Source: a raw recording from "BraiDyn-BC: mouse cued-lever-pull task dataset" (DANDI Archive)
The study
25 water-restricted, head-fixed mice were trained over 15 sessions to pull a lever with the right forelimb within 1 s of a tone and hold it for water. The collection was made to relate cortex-wide activity to movement and to behavioural change during learning.

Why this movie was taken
One recording of many, not chosen for its content; training day 6, awake female VGluT1-Cre::Ai162 mouse, 116 days old. Wide-field imaging through intact skull; GCaMP6s in excitatory neurons reports population calcium, not single cells. Olfactory bulbs top, visual cortex bottom, left hemisphere left. Left panel: blue-excited fluorescence, fixed contrast. Right panel: blue minus violet dF/F against each pixel's 25th percentile in the clip, -4.7% (black) to +22.5% (white); some blood-flow signal may remain on vessels. 199 frames, 0-59.4 s, about 0.3 s apart, each averaging 9 raw frames, so faster changes are blurred. No bleaching correction; no spatial scale. Tones (0.2 s): missed at 3.9, 9.4, 59.3 s; followed by a successful pull at 35.5 s; water at 36.3 s. Pull bouts: 14.2-15.2, 17.2-17.9, 20.0-21.3, 24.2-24.8, 28.1-28.4, 30.8, 36.2-39.2, 42.8-49.1, 52.0-52.9, 53.9-54.4 s. Licks: intermittent at 2.8-14.2 and 35.8-57.9 s.

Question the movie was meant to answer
How, where and when does activity across the dorsal cortex vary, if at all, with tones, lever pulls, licking, water and body movement?

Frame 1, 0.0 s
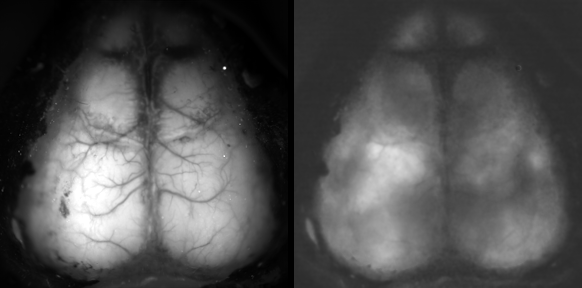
The dorsal cortex of an awake mouse is seen here through intact skull, from the olfactory bulbs through frontal motor and parietal somatosensory areas to visual cortex. Spiking excitatory neurons admit calcium, which GCaMP6s reports as a slow, pooled population signal that includes dendrites and axons. Motor cortex sends commands to limbs and tongue, mostly crossed, while somatosensory cortex receives touch and limb-position feedback through the thalamus. The left hemisphere should therefore be most concerned with the right forelimb that pulls the lever. The experiment asks how tones, pulls, licks and water engage these areas midway through training.

The cortex is already active and lopsided before any logged tone, pull or lick. Calcium is highest in left parietal cortex, probably limb and trunk somatosensory areas, while the matching right territory is only modestly raised. Posterior-lateral cortex, probably visual, is moderately elevated on both sides, and a small focus stands out in right lateral cortex; frontal motor and midline posterior cortex are quieter. An unlogged paw or postural movement could explain the left-sided pattern, as could spontaneous activity, and one frame cannot separate them. Uncorrected bleaching may lift early values broadly, but would not readily produce this asymmetry.

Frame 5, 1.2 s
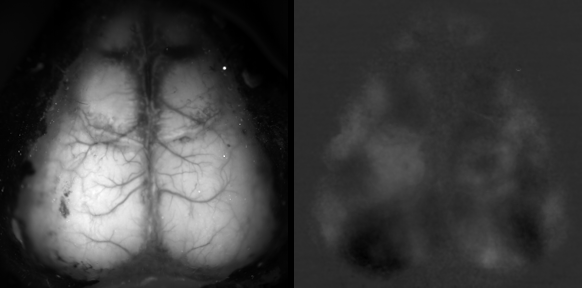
The cortex is coming down from a widely shared bout of firing. Left parietal calcium is almost unchanged at 0.3 s, then fades steadily and is only slightly raised by 1.2 s, while the other raised areas sink as well. A fall over about a second suits GCaMP6s clearing after excitatory firing drops; it is far too fast for bleaching to be the main cause.

The areas do not fall together. A patch at the posterior edge of right cortex, probably visual, rises to about 0.6-0.9 s while the rest declines, then fades too. By 1.2 s, posterior-lateral cortex on both sides, more strongly on the left, has dropped below its clip baseline. That probably reflects a lull in visual-area firing, though imperfect blood-flow correction could deepen it.

No tone, pull or lick is logged here, and the load sensor puts body movement at only 0.4 of the session average over the first two seconds. The fall therefore fits a mouse that is still, perhaps after moving before the clip began; a spontaneous bout remains possible.

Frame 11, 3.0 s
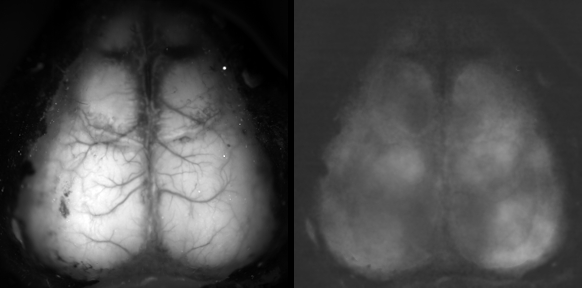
The cortex moves from a visual-area bout confined mostly to one hemisphere into widespread activation as licking begins. From 1.8 s, calcium rises along the posterior rim of right visual cortex, then fills the lateral territory that had been below baseline at 1.2 s. Meanwhile frontal and parietal areas keep sinking until 2.4 s, so the visual rise is not simply a brain-wide change. Input from the left visual field or spontaneous spread through local connections could produce it.

By 2.7 s calcium climbs across both hemispheres, and by 3.0 s left parietal, broader right parietal and frontal motor areas stand out. Orofacial and postural movement, sensory feedback and arousal probably recruit them together. Licks start at 2.8 s, but 0.3 s averaging cannot show which came first. The tone is still to come and no pull is logged. Tissue at the cortical edge brightens too, so motion or blood-flow residue may add to the diffuse component, but less readily explains the regional foci.

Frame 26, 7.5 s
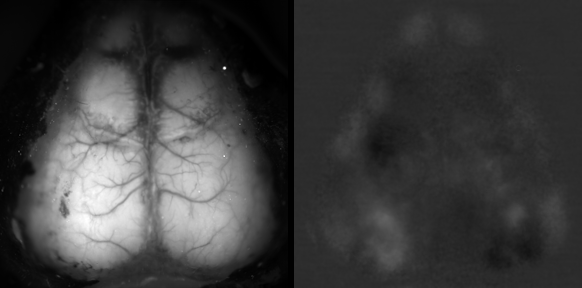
The cortex sustains the activation for over three seconds, then falls quiet without the tone producing a pull. The left medial parietal focus, probably hindlimb or trunk somatosensory cortex, is already intensifying by 3.6 s, before the tone at 3.9 s, and is brightest at 4.8 s (about 15%) alongside a weaker right counterpart. The load sensor reports body movement at 2.0 and then 2.7 times the session average here, the strongest of the clip, with two lick bouts (2.8-4.4 and 5.2-6.2 s). Body movement and the feedback it generates therefore explain this rise better than the tone does, although the tone could add to the later part.

The active areas then shift. Left visual cortex strengthens to about 5.1 s and stays high as the left parietal focus fades, while right frontoparietal cortex stays raised to 6.6 s. The olfactory bulbs also brighten, perhaps with sniffing. Medial posterior cortex, probably retrosplenial, joins only weakly.

By 7.5 s most areas are near baseline, and left lateral somatosensory and right visual patches lie below it. Movement has also dropped, to 0.6 of average over 6-8 s, so excitatory firing has probably fallen with it; delayed blood-flow residue may deepen the troughs.

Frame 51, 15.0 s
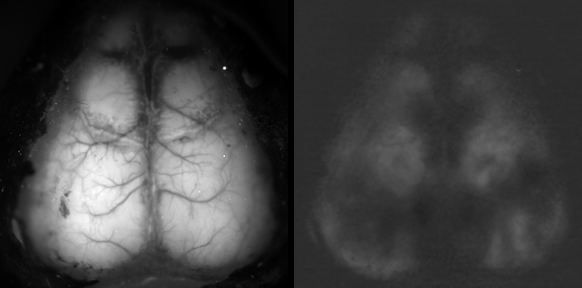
The visual areas fire two brief, bilateral volleys that somatosensory cortex does not share, and each is followed about a second later by somatosensory activation. The first volley peaks at 8.1-8.4 s at about 13% and is fading by 8.7 s, when parietal cortex sinks well below baseline while medial frontal and lateral patches rise. By 9.9 s, parietal and frontal areas are raised, most strongly at the left medial parietal focus. The missed tone at 9.4 s may contribute, but licks at 9.3-9.8 s and the feedback they bring fit as well.

Activity then collapses, with both visual areas deeply suppressed by 12.6 s. The second volley peaks at 13.5 s, while parietal cortex is at its lowest and the load sensor shows the body almost motionless (0.1 of average over 12-14 s). Body movement therefore did not drive it; spontaneous firing, visual input or arousal could have.

The first pull starts at 14.2 s. Parietal calcium crosses baseline by 14.4 s, about twice as high on the left at 14.7 s (5.3 against 2.8%), then evens out by 15.0-15.3 s. The early left bias suits the right forelimb, and the later symmetry suits wider body movement. Such fast swings argue against bleaching, though blood-flow residue may deepen the troughs.

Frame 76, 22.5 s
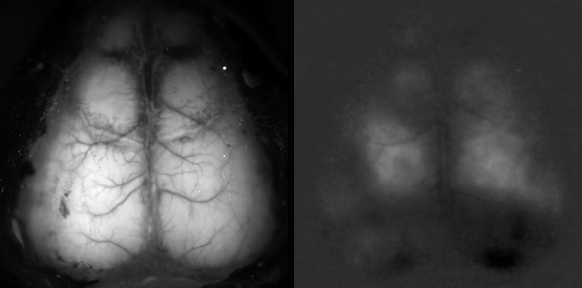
The visual and somatosensory areas activate together around each of two pulls, with visual cortex first. Once the first pull has ended, calcium drops below baseline across frontal, parietal and lateral cortex by 16.2 s. As the second pull begins, visual cortex is bright on both sides at 17.4 s while parietal areas have only just risen. By 18.0 s, just after release, visual calcium reaches about 15% and both parietal regions 6-8%, with lateral areas and the left olfactory bulb joining. The somatosensory response is therefore clear but brief; by 18.6 s only right parietal cortex stays faintly raised.

The third pull starts with visual cortex up and parietal patches just recovering from a trough at 20.1 s. Both then climb through the pull, visual cortex peaking at 21.6 s and parietal cortex at 21.9 s (12-14%), with small frontal foci. Somatosensory calcium outlasts the pull at 22.5 s, while right visual cortex falls well below baseline.

The load sensor follows the same course, near zero at 18-20 s (0.2), 2.2 times average at 20-22 s and 0.2 again at 22-24 s. Limb and body movement with its feedback therefore explains the somatosensory surges well, and their bilateral pattern argues against a right-forelimb signal alone. No tone or lick is needed.

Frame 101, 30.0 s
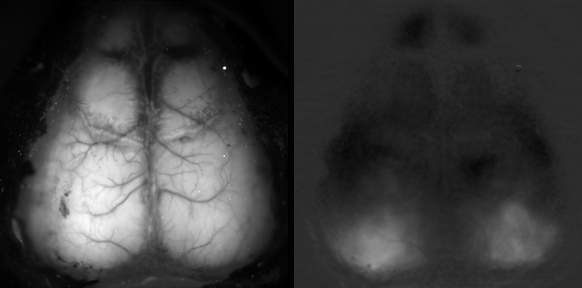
The cortex activates broadly around each of two brief pulls, but the leading areas differ. Somatosensory calcium drains by 23.7 s. Left visual and left anterior parietal cortex are already climbing at 24.0 s, and activity spreads across both hemispheres during the fourth pull (24.2-24.8 s), peaking at 24.6 s. A focus in left anterior parietal cortex, probably forelimb somatosensory, is strongest (about 15%, against 10% on the right), as right-paw feedback would predict. The olfactory bulbs peak later, at 25.2 s, as the cortex is already fading.

Between pulls, parietal areas sink to deep, nearly symmetrical troughs at 26.4-27.6 s, while visual cortex stays patchily active, first more on the right, then the left. Around the fifth pull, visual cortex leads, then both areas peak at 28.8 s, just after release, with parietal cortex rising only moderately and without left bias. By 30.0 s parietal calcium is below baseline again, but visual activity persists.

The load sensor shows 1.6 and 2.0 times average movement in the two active periods and only 0.2 between them. Movement therefore accompanies the parietal surges, whereas visual firing continues without it. Sniffing perhaps adds the bulb signal, and brightening beyond the cortex suggests some motion or blood-flow residue.

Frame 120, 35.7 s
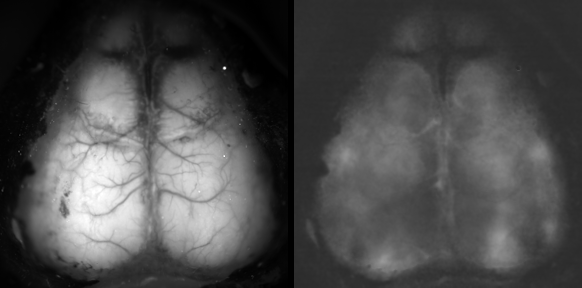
The cortex activates around the sixth pull, fires a brief visual volley on its own, and then activates widely near the tone before the successful pull registers. Visual cortex has been raised since before 30.0 s; parietal patches rise on both sides by 30.9 s, just after the pull starts, and spread laterally by 31.8 s. Without left bias, and with movement at 1.8 times average, this suits limb and postural feedback better than a right-forelimb command alone. Calcium then collapses as movement falls to 0.4, leaving bilateral parietal troughs at 33.9 s.

Visual cortex then surges on both sides within one step to about 13-18% at 34.5 s, with retrosplenial cortex joining and parietal cortex still below baseline. By 34.8 s the volley is fading and parietal cortex has risen. All of this precedes the tone at 35.5 s, so neither tone nor pull caused it.

By 35.7 s frontal and parietal areas and paired lateral foci, probably whisker or orofacial somatosensory cortex, are raised. Some of this may be tone response or preparation for the pull logged at 36.2 s, but spontaneous arousal and starting mouth movements (licks from 35.8 s) also fit. The midline sinus and a joining vein stand out too, so blood-flow or motion residue contributes.

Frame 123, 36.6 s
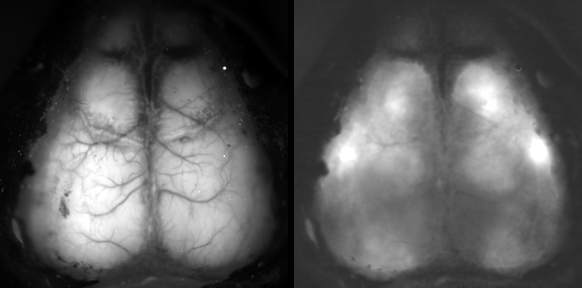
The cortex switches into a strong frontal and orofacial pattern as the mouse licks, pulls the lever and gets water at 36.3 s. The paired lateral foci start first, climbing from about 3% at 35.4 s to 9% at 35.7 s and 14-15% at 36.0 s, around the tone and first lick and before the pull at 36.2 s, so water cannot have started them. Frontal motor cortex is also climbing by 36.0 s but rises most steeply between 36.3 and 36.6 s, when the lateral foci reach the display ceiling. In other mice silencing tongue-jaw motor cortex impairs licking (PMC6859494), so these areas probably combine tongue and jaw commands with touch from the mouth.

Parietal limb areas rise more moderately on both sides, and the frontal peak is stronger on the right. A right-forelimb command alone would favour the left, so mouth movement fits better. However, earlier licks without water came with frontal activity of only about 4-6%, so licking alone does not explain the frontal surge, and reward, effort and arousal probably add.

Medial posterior cortex rises only to 5-6%, the right visual focus weakens and the olfactory bulbs dim, so this is not uniform arousal. The midline sinus does not brighten further as cortex does, making blood-flow residue an unlikely main cause.

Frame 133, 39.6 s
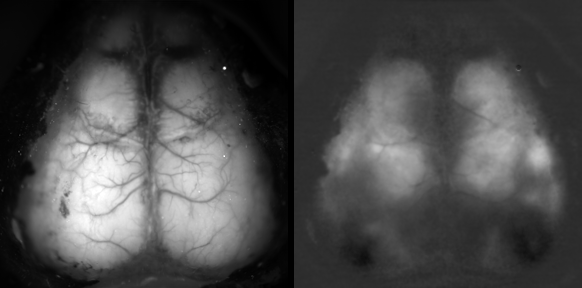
The cortex shifts from the frontal and orofacial pattern to one dominated by parietal limb areas as the long pull ends at 39.2 s. Right frontal motor cortex peaks around 36.9-37.2 s, after water, then fades steeply with the lateral foci by 38.1 s. Lick contacts continue to 40.0 s, so this decline is not simply the end of licking; the first intense, reward-related activity has probably waned. The right lateral focus stays brighter than the left.

Parietal cortex dips less and climbs again on both sides by 38.7-39.0 s, so it is not simply a decaying remnant. A small focus at the front of left parietal cortex, probably forelimb somatosensory, sharpens here, as right-paw feedback from holding or releasing the lever would predict. It abuts a vein, so blood-flow residue could add to it. The broad bilateral rise again suggests posture or body movement, which the load sensor puts at 1.8 times average over 38-40 s.

Visual cortex meanwhile falls into paired lateral troughs by 39.6 s. After the third pull, too, somatosensory calcium outlasted the visual signal, but here visual cortex was already sinking while the lever was held.

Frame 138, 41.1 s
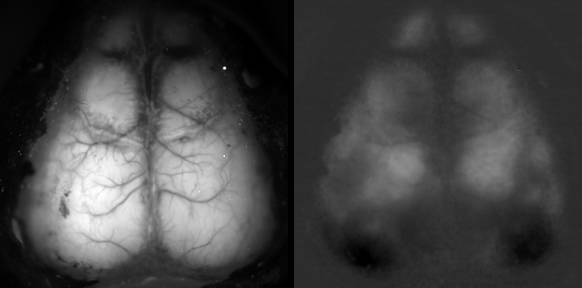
The cortex winds down after the long pull, while the olfactory bulbs activate on their own. Frontal motor calcium and the right lateral focus fade steadily to about 40.8 s, over a time that suits falling excitatory firing plus GCaMP6s decay. Orofacial drive has probably weakened, since the lick bout stops at 40.0 s and only one later contact is logged, at 40.9 s. The small left anterior parietal focus also melts away within about two seconds of release, as expected if paw feedback fed it, though this does not prove the link.

Medial parietal cortex, probably hindlimb and trunk, holds up better on both sides and brightens slightly by 41.1 s. The load sensor stays near 1.9 times average over 40-42 s, so body movement continues without a lever pull and probably sustains it.

Both bulbs emerge from 39.9 s and stay raised from 40.5 s while frontal cortex falls. That favours local input, perhaps sniffing, over shared arousal, though bulb blood flow could contribute. The lateral visual troughs deepen, more so on the left, while somatosensory cortex stays active; delayed blood-flow residue may exaggerate them.

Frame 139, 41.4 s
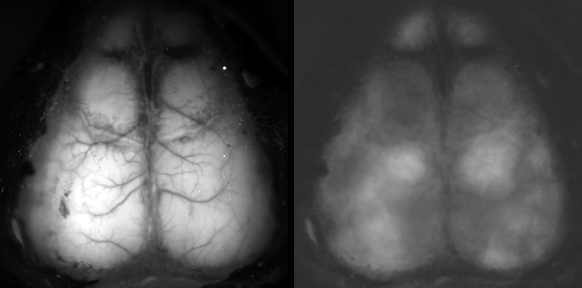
The visual cortex fires abruptly on both sides, ending its suppression within one 0.3 s step. The lateral territories that were deep troughs at 41.1 s are now raised, with a broad patch on the left and a smaller focus at the posterior edge of right cortex. A synchronous volley of excitatory spiking, which GCaMP6s can report this quickly, fits better than blood-flow recovery, which normally takes longer. Tissue beyond the left cortical edge also brightens, so movement may add to the signal.

Medial parietal cortex stays active and brightens too, to about 12% on both sides, while left frontal cortex remains low. Visual and somatosensory areas are therefore active together, as they were around the second to fifth pulls, so their opposition is only one of the cortex's patterns.

No tone or pull coincides, and the next pull is logged 1.4 s later, but the load sensor shows body movement at 1.9 times average over 40-42 s. Movement and the arousal that comes with it are therefore likely contributors. A visual input or spontaneous activity could also drive the visual volley; early pull preparation is possible but unproven.

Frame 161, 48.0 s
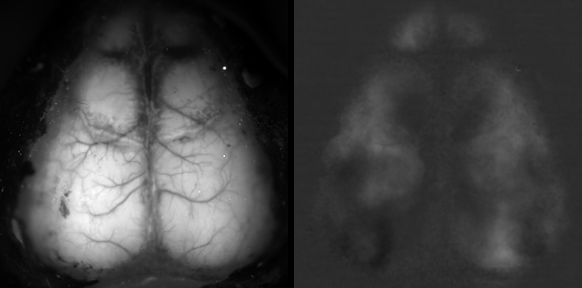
The cortex activates widely before the second long pull, then quiets while the lever is still held. Parietal and visual areas on both sides reach near their peaks by 41.7-42.0 s, about a second before the logged onset at 42.8 s. The load sensor is already at 1.9 times average, so body movement and arousal probably contribute along with any preparation.

By 43.5 s calcium is strongest in a left band running from medial parietal limb cortex posterolaterally, probably into trunk or whisker cortex, while left frontal cortex stays low. The left bias suits right-body feedback, but the band reaches beyond likely forelimb cortex, suggesting wider body or whisker movement. Its posterolateral end outlasts the rest at 44.7 s. The olfactory bulbs reach their highest level of the clip so far at about 42.3-44.1 s, perhaps with sniffing.

A right visual focus strengthens by 46.2-46.8 s as the left weakens, suggesting separate drive. The left anterior parietal focus also reappears beside its vein, modestly supporting paw feedback during holding. By 48.0 s most areas have fallen to a few per cent and part of left visual cortex is below baseline, although the pull lasts until 49.1 s and movement averaged 1.6 over 46-48 s. Sustained holding therefore does not require strong, broad activation.

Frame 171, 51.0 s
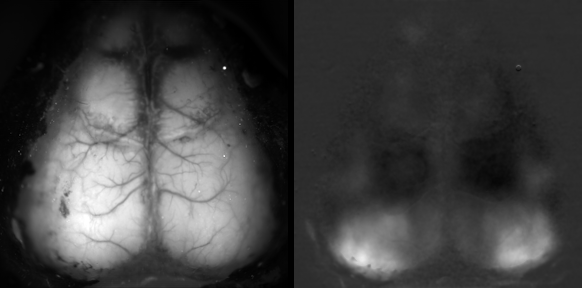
The cortex hands activity from frontal and somatosensory areas to visual cortex after the second long pull ends. Modest calcium persists in lateral frontal and parietal areas, and in the olfactory bulbs, until 49.5 s. The left anterior parietal focus lasts to about 49.2 s and is weaker at 49.5 s, just after release at 49.1 s. It also faded after the first long pull, which modestly supports right-paw feedback.

Parietal calcium drops by 50.1 s, becoming paired troughs at 50.4 s while lateral frontal activity lingers. The right visual focus strengthens first; left visual cortex then ignites along its posterior rim at 50.4 s and fills forward by 50.7-51.0 s. This staggered recruitment suggests spread through local connections or sequential inputs. Medial posterior cortex, probably retrosplenial, joins only weakly.

The load sensor reads 0.1 of average over 50-52 s, so the somatosensory troughs coincide with a motionless body and the visual surge does not come from body movement. No tone or lick coincides. Spontaneous activity, visual input or arousal before the pull at 52.0 s could drive it; in other head-fixed mice body movement also falls before self-initiated lever pulls (PMC9671502). Residual blood-flow signal may deepen the parietal troughs.

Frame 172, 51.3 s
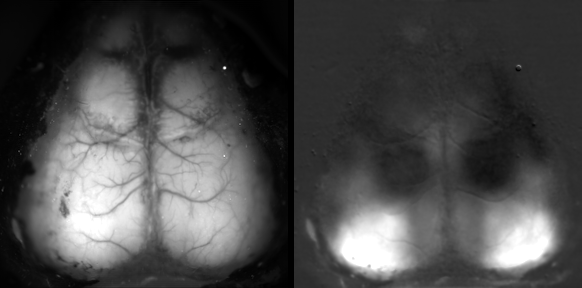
The visual cortex intensifies its shared volley, and parts of both hemispheres now reach the display ceiling within one 0.3 s step. Excitatory neurons there are probably still firing strongly, because decaying GCaMP6s signal alone could not produce this rise. Activity also extends into medial posterior cortex, probably retrosplenial, into a medial strip farther forward and along the lateral margins, more clearly than the weak recruitment at 51.0 s. Visual-retrosplenial connections or a common arousal input could link these areas.

The paired parietal dips persist while their surroundings brighten, so somatosensory limb areas remain outside the volley. The same arrangement, visual cortex active over silent parietal cortex, marked the volleys at 13.5 and 34.5 s.

Vessel edges appear in relief, but any shift of the image is under a fifth of a pixel and the load sensor shows the body almost still (0.1 of average over 50-52 s). Body movement is therefore an unlikely cause of the volley, and motion residue can explain only the vessel edges. Visual input, spontaneous activity or arousal before the pull at 52.0 s remain possible; no tone or water coincides.

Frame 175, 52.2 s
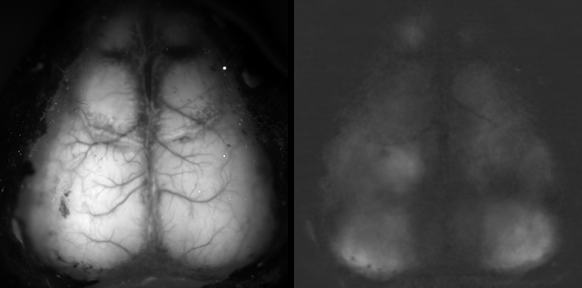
The cortex passes activity from the visual volley to left somatosensory cortex as the next pull begins at 52.0 s. Visual calcium is already falling at 51.6 s and drops steeply by 51.9 s, while retrosplenial and medial signals return near baseline. Visual firing has therefore probably fallen sharply, leaving mostly indicator decay, with the right side fading less by 52.2 s.

Left parietal cortex is still no higher than baseline at 51.9 s and the right is below it. Within the next step, left medial parietal cortex jumps to a distinct focus of about 6%, too abruptly for blood-flow recovery alone, whereas its right counterpart reaches only about 2%. This left bias suits right-body feedback or command during the pull, although the focus probably includes hindlimb or trunk cortex, so posture may contribute. A lick bout also begins at 52.0 s and the load sensor climbs from 0.1 to 1.6 times average, so the modest bilateral frontal and lateral rises fit mouth and body movement.

The visual-to-somatosensory order thus recurs, here as the mouse passes from stillness to movement. Vessel relief has largely gone by 51.9 s. The left olfactory bulb also brightens, perhaps with sniffing.

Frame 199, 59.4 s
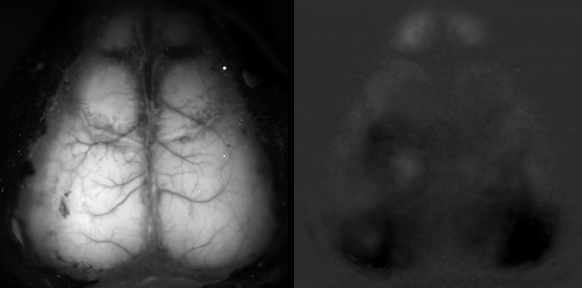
The parietal limb areas sustain activity through the last two pulls and well beyond them, while visual cortex stays mostly suppressed. By 53.4 s both somatosensory territories are active, the left about twice as strongly, as right-body feedback predicts. That bias fades by 57.0-58.2 s, with both sides still raised nearly four seconds after the final release. Indicator decay alone is unlikely to last so long, so firing continues; the load sensor stays at 1.6-1.7 times average throughout 52-58 s, with licking to 56.0 s and again at 56.8-57.9 s, so body and mouth movement probably sustain it.

Visual troughs are deep on both sides by 54.6 s. The right stays below baseline, while the left repeatedly returns near it, as at 55.2 and 57.0 s, before sinking again, so the hemispheres are not locked together.

Parietal calcium collapses between 58.2 and 59.4 s, leaving a faint left medial focus. Licking stops at 57.9 s and movement falls to 0.7 of average over 58-60 s, so the drop follows the end of movement. The tone at 59.3 s comes too late to explain most of this decay, and the clip ends before any response can be judged. The olfactory bulbs stay raised throughout, again suggesting local drive such as sniffing.

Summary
The dorsal cortex works as linked regions whose excitatory populations fire in shared but shifting patterns; GCaMP6s reports these as pooled calcium with slow decay. Here activity came in bouts lasting from under one to several seconds. At 0.0 s left parietal cortex led without any logged event, then faded by 1.2 s in a still mouse. Broad activation accompanied the first licks and strong body movement at 3.0 s and preceded the missed tone.

Visual cortex fired brief bilateral volleys while parietal cortex was at or below baseline (8.1, 13.5, 34.5, 51.3 s), each followed by parietal activation within about 0.3 to 1.5 s. Around several pulls both areas were active together, visual cortex rising first (18.0, 21.6, 28.8 s). Around the successful pull, licking and water, paired lateral foci rose from 35.7 s and frontal foci peaked by 36.9 s, probably orofacial sensory and motor areas. Parietal limb areas dominated by 39.6 s. The second long hold outlasted much of its broad activation (48.0 s). After the 51.3 s volley, left parietal cortex took over at 52.2 s. Parietal activity lasted to about 58.2 s and collapsed by 59.4 s.

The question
The movie answers partly. The clearest link is between parietal limb cortex and body movement. Across two-second periods parietal calcium followed the load sensor (correlation about 0.7), averaging about 8% above 1.5 times average movement and under 1% below half of it; two later sessions of this mouse show the same. Visual cortex followed movement only weakly and kept firing in stillness. Pulls usually brought parietal activity on both sides, but similar activity without pulls (3-6, 9.9, 41.4 s) shows they are not required. Left bias at some pulls (14.7, 52.2-54.9 s) suggests an added right-forelimb part.

The frontal and lateral pattern at 36.0-37.2 s is the strongest in those areas. Mouth movement fits its location, but lick bouts without water brought frontal activity of only about 2-6%, so licking alone does not explain it; with one reward, water, pull, tone and arousal cannot be separated. Tone effects are unresolved: activity preceded the 3.9 s tone, licks coincided with the 9.4 s tone, and the clip ends just after the last.

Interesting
1. Visual and somatosensory areas opposed each other at some moments (13.5, 51.3, 59.4 s) but were more often raised together, so opposition is not the rule. Visual volleys over silent parietal cortex at 13.5 and 51.3 s came when the body was almost motionless, just before a pull and renewed movement. A state of still alertness, spontaneous firing or visual input could explain them. I am confident in the pattern and unsure of its cause. Pupil and eye video, tests in darkness and finer movement timing would help.

2. The olfactory bulbs stayed raised while cortex fell (40.5-41.1 and 59.4 s), and dimmed when frontal cortex surged (36.6 s). Sniffing could drive them separately. Confidence is moderate in the dissociation and low in the cause. Recording breathing, and imaging calcium-insensitive fluorescence as a control, would test this.

3. A small left anterior parietal focus stood out during long pulls (39.0, 47.1 s) and some brief ones (18.0, 24.6 s), and faded after release; it was also present at 0.0 s without a pull. Limb displacement activates the opposite forelimb somatosensory cortex in other mice (PMC10097678), so it may carry paw feedback. Confidence is moderate, because it lies beside a vein but stood out more during pulls than in other active periods, here and in two later sessions. Mapping it by paw touch, then aligning many releases or blocking paw sensation, would test this.

